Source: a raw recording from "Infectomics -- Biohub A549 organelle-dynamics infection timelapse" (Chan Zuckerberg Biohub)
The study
Live A549 human lung adenocarcinoma cells carrying fluorescent reporters were imaged in 3D over time on Mantis, a correlative label-free and light-sheet microscope. With this marker, 81 fields were filmed in each of three conditions: uninfected, Dengue virus (MOI 5) and Zika virus (MOI 5).

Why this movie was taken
It is one field of many in an organelle-dynamics infection timelapse, not chosen for what it shows; it may be uneventful. The well received Zika virus at MOI 5. Left: fluorescence, green = CAAX-mScarlet (plasma membrane), magenta = H2B-IFP (nucleus). Right: label-free phase of the same field, one plane. No channel reports which cells are infected. 11 frames, 120 min apart, 5 to 25 h after infection (taking the archive's 'hours post perturbation' as the first frame); 0.260 µm per pixel. Fluorescence is a projection that may not span the cells' whole depth, reduced in size, gamma 0.7, fixed contrast; the brightest parts can saturate. Bleaching, drift and focus are uncorrected. Events shorter than 2 h can be missed, and fields of one well can overlap.

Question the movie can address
What, if anything, changes in the cells' shape, membrane, nuclei, number and position over this period?

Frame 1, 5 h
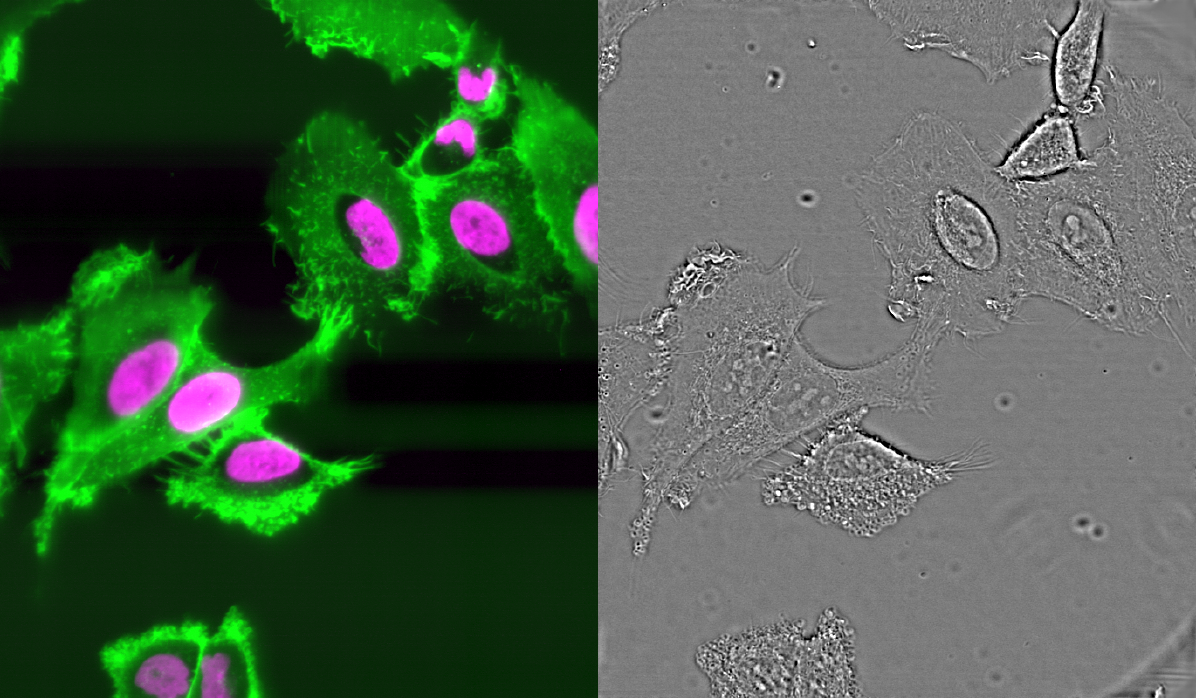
These A549 lung epithelial cells spread on a substrate through actin-driven protrusions and adhesions, and sparse cells like these keep crawling and dividing. CAAX-mScarlet, tethered to the inner leaflet of the plasma membrane by a lipid, outlines edges, ruffles and filopodia; H2B-IFP sits in nucleosomes and so reports nuclear shape, chromatin condensation and division. Zika virus is known to enter by endocytosis and replicate its RNA on remodelled endoplasmic reticulum, away from both markers. The experiment therefore asks whether infection eventually shows itself indirectly, as rounding, vacuoles, membrane blebbing, nuclear distortion or cell loss.

At 5 h the cells look alive and attached. Most are flat, with smooth oval interphase nuclei and, in phase, visible nucleoli. CAAX concentrates in ruffled margins and fine filopodia, while one cell of the central group stretches a long arm toward the upper cluster, and its lower neighbour touches it through thin membrane fibres. Two small, thicker cells in the upper cluster have compact, notched nuclei; they are probably recent daughters that have not yet respread, though stressed cells could look similar. Nothing here identifies an infected cell, and at this stage viral replication would probably be too early to alter overall shape.

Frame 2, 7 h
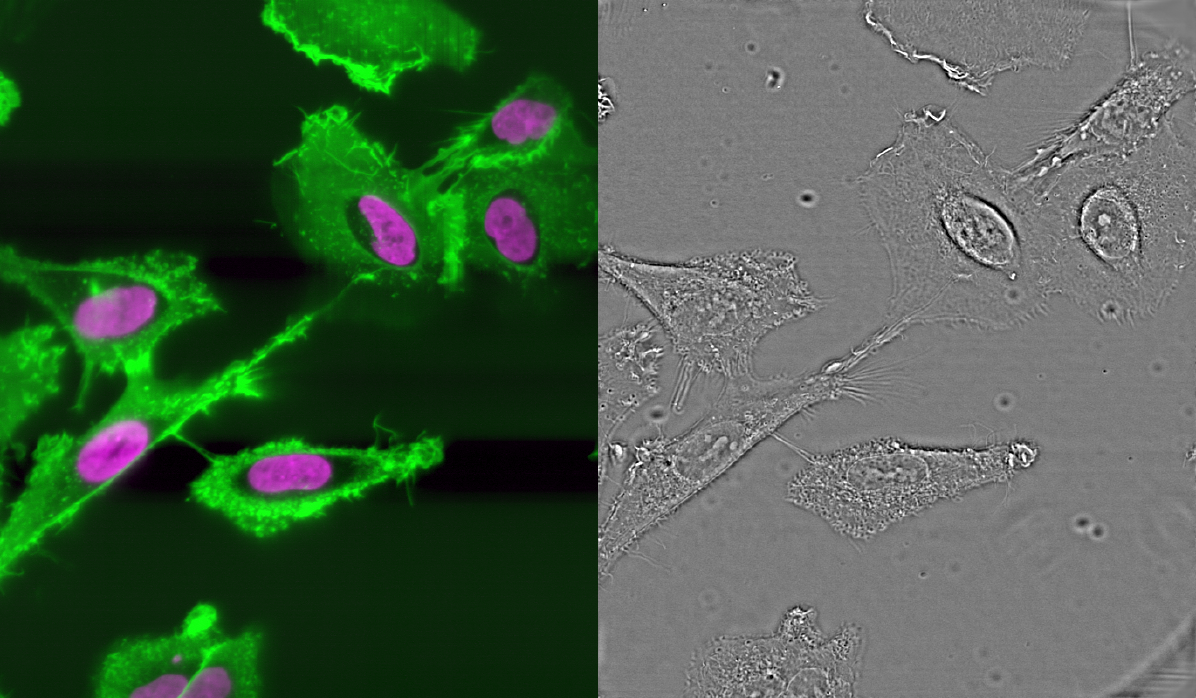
The central cells are pulling apart by active crawling, with myosin contraction probably hauling their bodies along while old adhesions let go slowly. The two nuclei that lay side by side are now well separated, and a CAAX-rich membrane bridge still joins their cells. The arm-bearing cell has moved away from the upper cluster, so its broad arm has thinned into a taut tether still reaching the flat cell there. That makes the arm look more like a trailing attachment than an advancing front. Its lower neighbour has elongated the opposite way, with a ruffled tip and one thin thread left between them.

In the upper cluster, one small thick cell has apparently flattened into a spindle with a smooth oval nucleus, which favours respreading over lasting stress. Its partner is no longer visible and probably crawled out of the field, though loss cannot be excluded. H2B is dimmer in most nuclei without condensation, so bleaching is likely. This motility needs no viral explanation.

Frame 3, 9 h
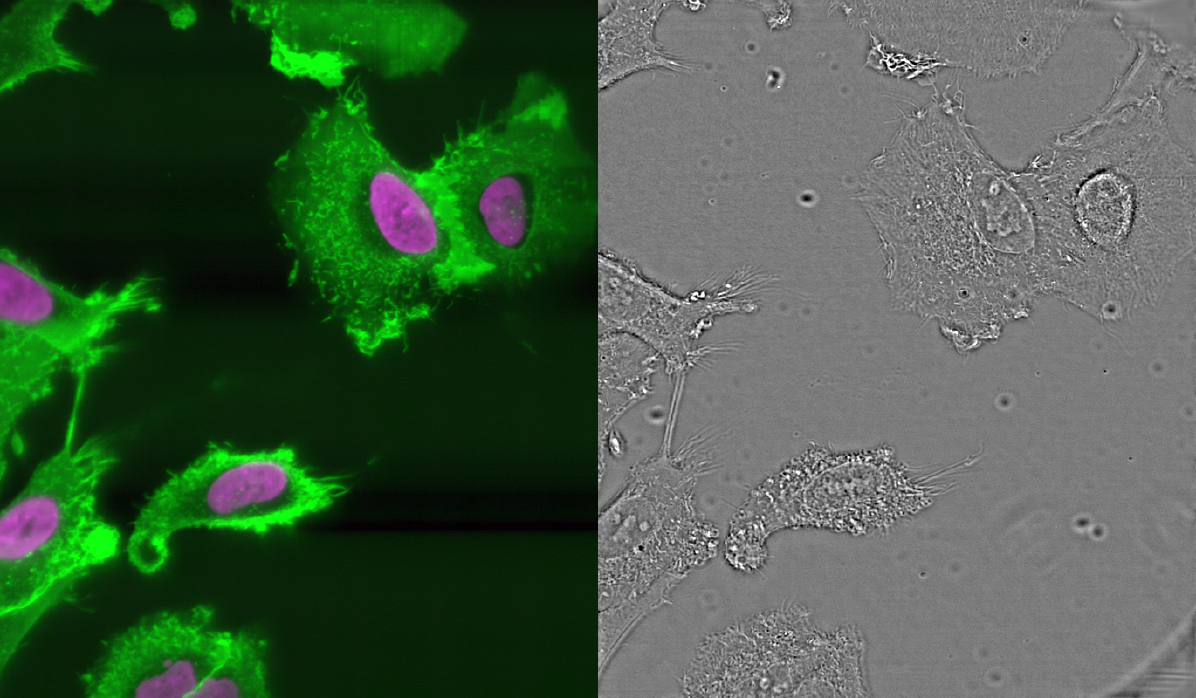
The central cells complete their separation by releasing old attachments and pulling them in. The arm-bearing cell has lost its tether to the upper cluster and withdrawn the whole arm as its body moved away, which supports a trailing attachment. Its broad bridge to the upper partner has thinned to a straight strand as both cells shifted outward.

The solitary lower cell has reversed: its ruffled far tip has withdrawn leaving fine fibres, while its nucleus moved back about 11 µm and a new curved process reaches toward the neighbour. That process ends in a CAAX-rimmed lobe, probably a ruffled edge, facing a membrane-rich bulb on the neighbour; what the bulb is remains unclear.

In the upper cluster, the flat cell extends a ruffled front into open space where the tether was, and the spindle cell's nucleus has left view, probably by crawling out. Visible nuclei remain uncondensed, so nothing here points to cell death.

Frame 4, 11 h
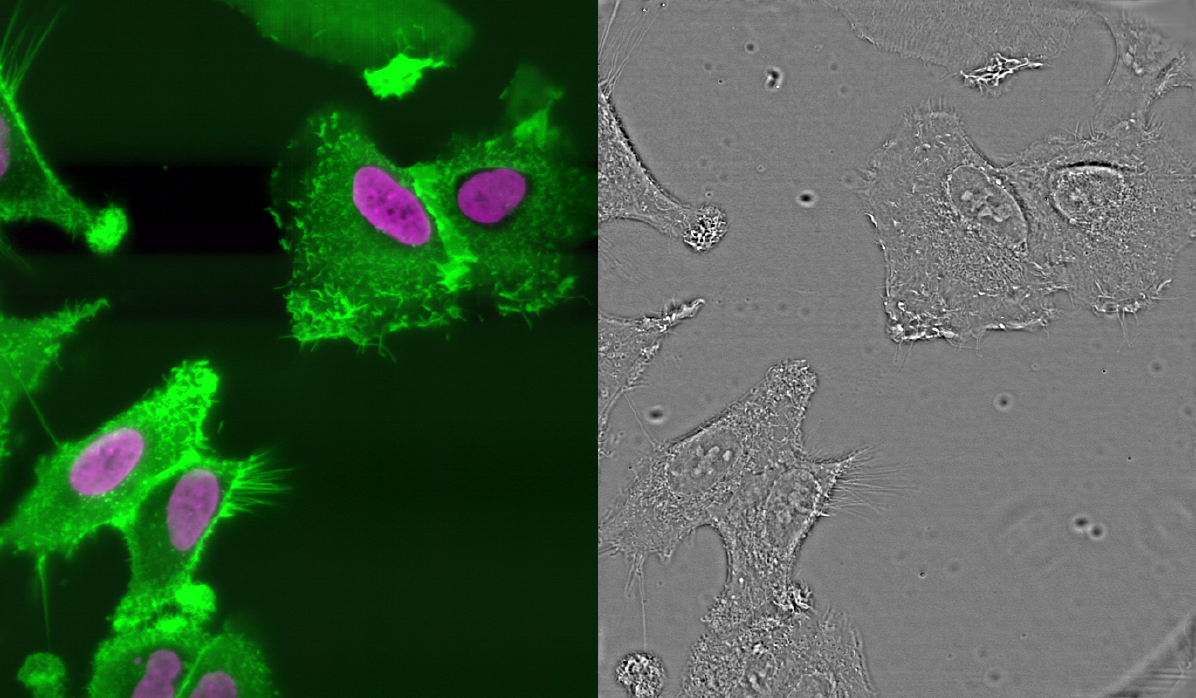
The two central cells have switched from separating to making contact again, as migrating cells do when their protrusions meet. The neighbour has crawled about one nuclear length (some 26 µm) toward the formerly solitary cell, which has swung around and moved about 15 µm to meet it. They now abut along a CAAX-rich border, where overlapping membrane or a young adhesion could give the signal. The solitary cell's curved process is gone, and its lower end now reaches the bottom cells. A fan of fine fibres on its outer side is probably mostly retraction fibres. The neighbour's strand to its upper partner has thinned to a thread, while its new ruffled lobe points into open space.

The flat upper pair stays together and broadens its ruffled lower margins. At the left edge, cells have shifted too much to match confidently; one now extends a process ending in a membrane-rich knob, and retraction fibres fan out from its opposite side, so the knob is probably its ruffling front. Visible nuclei remain uncondensed, and this contact-making argues against general cytopathic rounding by 11 h.

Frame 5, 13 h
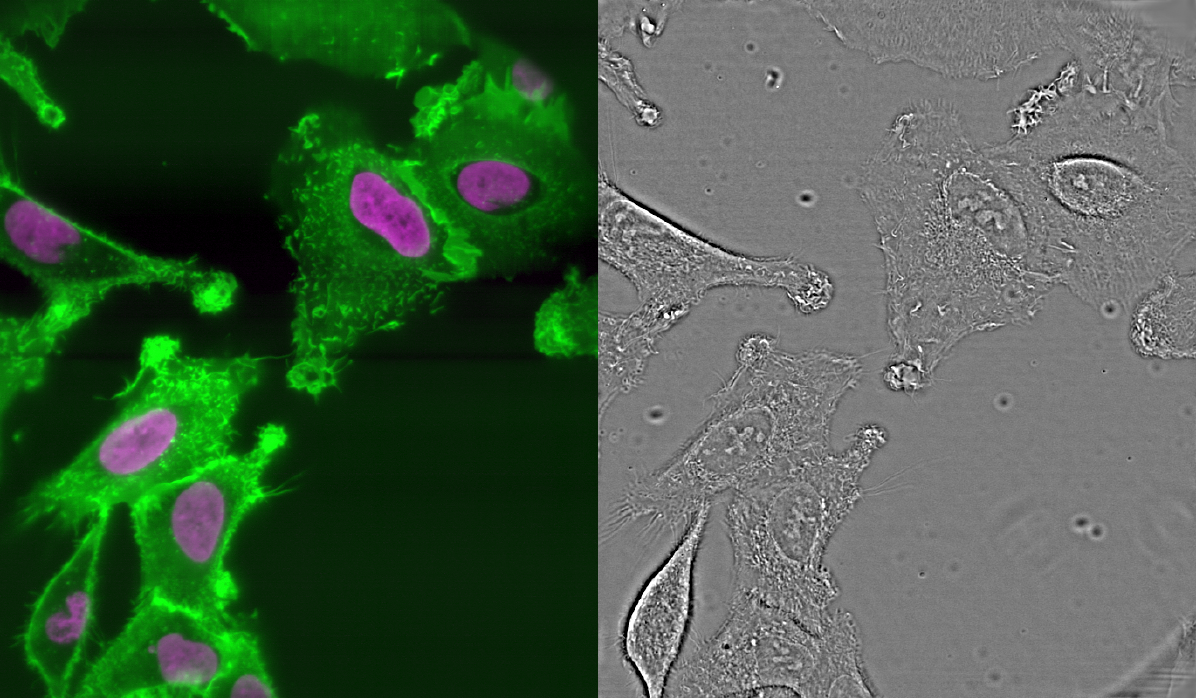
The central pair keeps its contact while the cells around it crawl inward, so migration is now crowding this part of the field. The pair's CAAX-rich border persists, favouring at least a short-lived adhesion. The lower partner has replaced much of its fibre fan with a protrusion ending in a ruffled knob. The flat upper cell has narrowed its broad lower margin into a similar tip, and a fine fibre now nearly bridges it and the central pair.

The left-edge cell's knob has advanced ahead of its incoming nucleus, as a ruffling front should. A thick spindle cell has entered from below and touches the pair.

The spindle, left-edge and bottom cells have indented nuclei; the bottom one was already lobed at 9 h. Zika replication vesicles are known to gather on one side of the nucleus in infected A549 cells [PMC13288479] and could press on it. However, uninfected fields of these cells contain many indented nuclei from the first frame, so squeezing or ordinary variation is at least as likely, and the central nuclei stay smooth. No visible cell is condensing its chromatin or detaching.

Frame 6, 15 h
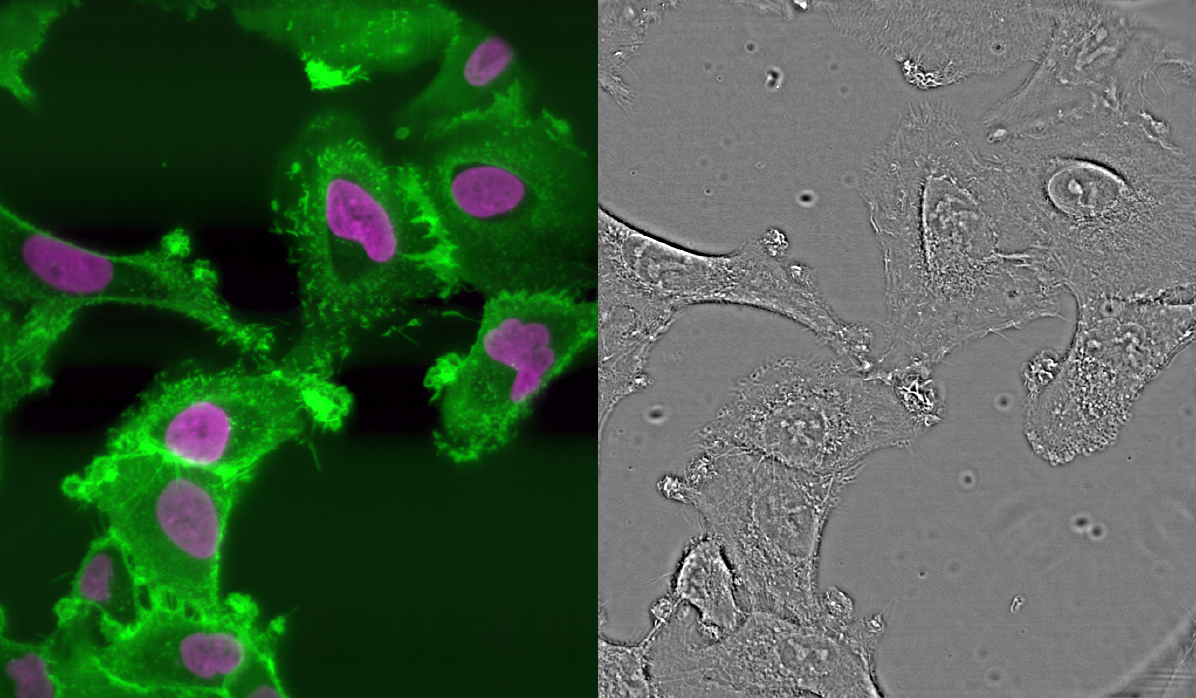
The migrating cells have closed the gaps between groups, so the field is becoming a loosely linked network. The upper central cell has swapped its top knob for a protrusion toward the flat upper cell. They now meet at a CAAX-rich ruffled tip whose owner is unclear, and the left-edge cell's front has reached the same spot. The lower partner has withdrawn its outer knob and ruffles on the opposite side, while the spindle cell has shortened and tucked in beside it.

Nuclear shape is changing in both directions. The left-edge nucleus has become smooth again, so its indentation was transient; passing pressure could explain it, or part of the nucleus lying outside the imaged depth. The flat upper cell's nucleus now bends around a CAAX-poor zone that phase shows packed with fine granules, and a cell entering from the right has a deeply lobed nucleus beside a similar zone. Organelles crowded there, possibly virus-remodelled ER, could exclude membrane signal and press on the nucleus, but neither marker can test this. Both cells remain spread, with no condensed chromatin.

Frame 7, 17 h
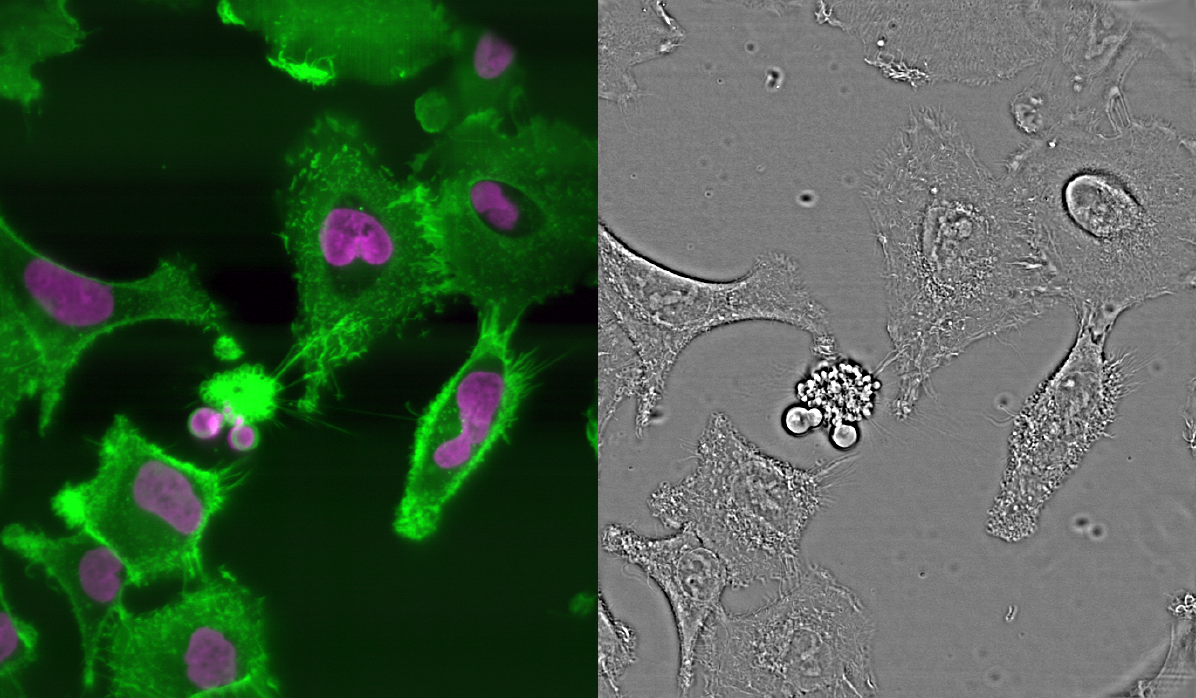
The upper central cell has died within one interval, in a way that looks apoptotic. Its spread body has collapsed into a ball of CAAX-rich blebs, and its H2B has broken into round, compact bodies. In apoptosis, caspases are known to cut adhesions, drive actomyosin contraction and fragment chromatin; here fine fibres still run from the corpse, probably old attachments left by the shrinking body. Its lower partner survives, withdrawn from their shared border with retraction fibres pointing toward the corpse. Zika could have triggered this death, but sporadic apoptosis occurs in uninfected cultures too.

The dying cell's nucleus was smooth at 15 h, while cells with bent nuclei live on, so indentation did not foretell this death. The flat upper cell's nucleus is now notched against its CAAX-poor zone, and the right-hand cell has elongated with a constricted nucleus. In the upper-right cell, H2B now fills only part of the CAAX-poor oval that phase outlines sharply, and its total signal has fallen by about 60%. A vacuole would push chromatin aside rather than remove it, and shrinkage would brighten it, so part of this nucleus has probably risen out of the imaged depth.

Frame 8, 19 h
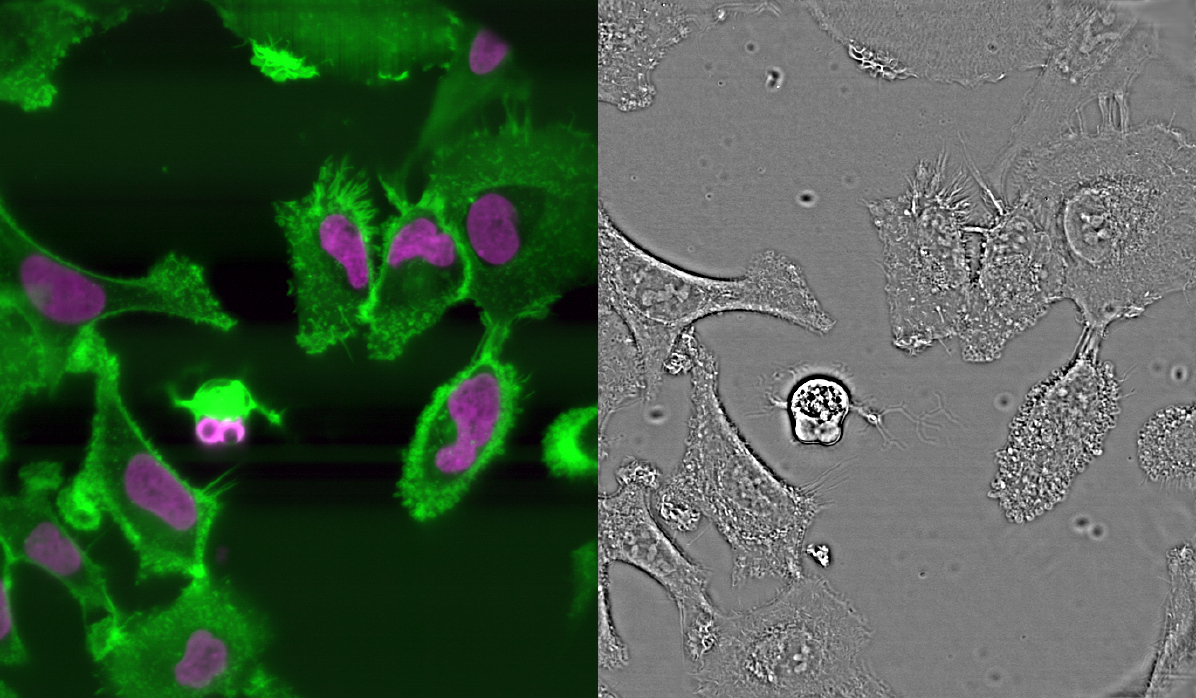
The flat upper cell has very probably divided within this interval. Two smaller cells occupy its footprint, separated by a CAAX-rich border, each with an uncondensed, curved nucleus. The two nuclei have nearly equal areas (about 190 µm²) and H2B totals within about 2% of each other, as sister chromatin sets should, and no neighbour is missing that could have slipped in. Mitosis and early respreading can fit within 2 h, and the fine fibres at the left cell's edge would suit respreading, although no mitotic figure was caught. If so, the mother's notched nucleus and CAAX-poor zone did not stop it from dividing.

The upper-right nucleus is again a smooth, full oval and its H2B signal has nearly doubled, so its chromatin had not been lost; part of it was probably outside the imaged depth at 17 h.

The corpse has gone from active blebbing to a compact body with a smoother outline. Its H2B lies in two bright rings, probably chromatin packed around cleared interiors, and no neighbour has visibly engulfed it. Its lower partner stays spread and sends a long process to the left-edge cell. The lower-right cell shortens with its nucleus still bent but uncondensed, so death has not spread visibly.

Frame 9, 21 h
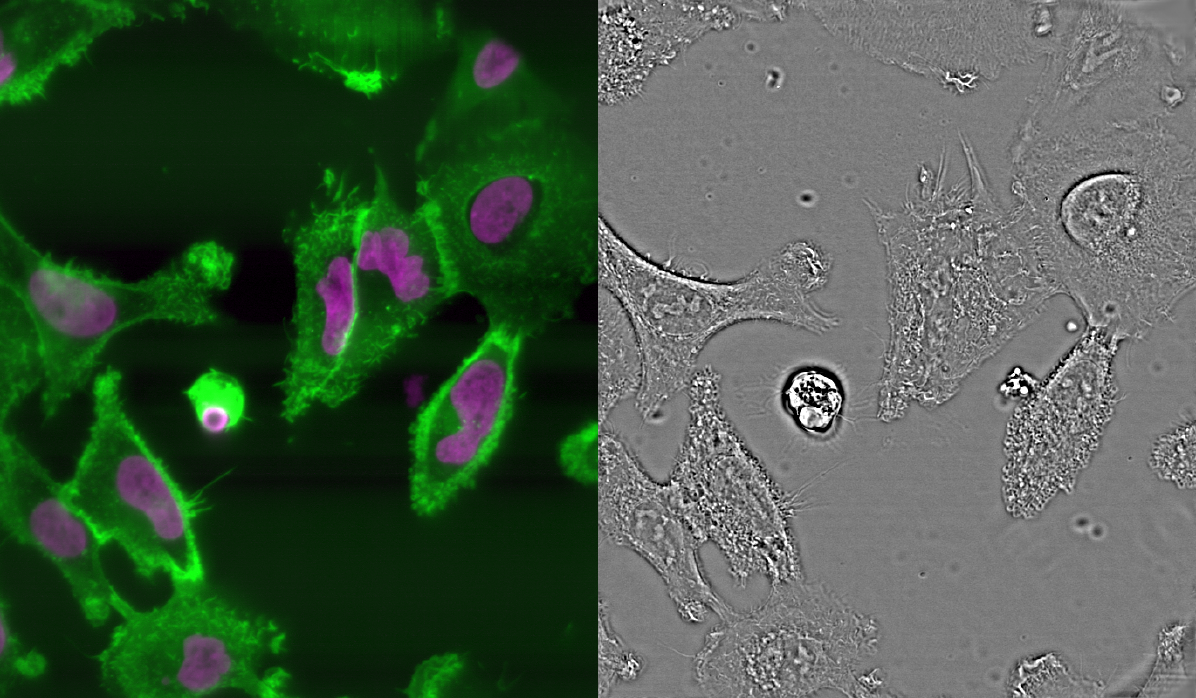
The two probable daughters have drawn together into one compact pair, closing the gap between them along a straight CAAX-rich border, as expected if cell-cell adhesion is pulling their edges tight. The left nucleus is stretched along that border. Its partner's nucleus has become deeply multilobed around the CAAX-poor zone, which favours continued deformation by packed organelles or cytoskeleton over simple recovery after division. Faulty mitosis could also leave lobes, and viral ER remodelling remains untested. Chromatin stays uncondensed in both.

The corpse has rounded up and lost its lateral attachments. Only one H2B ring is now evident and the corpse's visible H2B has fallen by about half, which favours loss of one body, or its movement out of the imaged depth, over simple overlap. A faint H2B-bearing fragment beside the lower-right cell is probably drifting debris.

The corpse's former partner has withdrawn its long process from the left-edge cell, and its nucleus is now indented. The upper-right nucleus shows a sharp phase rim around a full H2B oval, so that rim marks the edge of a thick nucleus and does not by itself show a vacuole or shrinkage. No second death is visible.

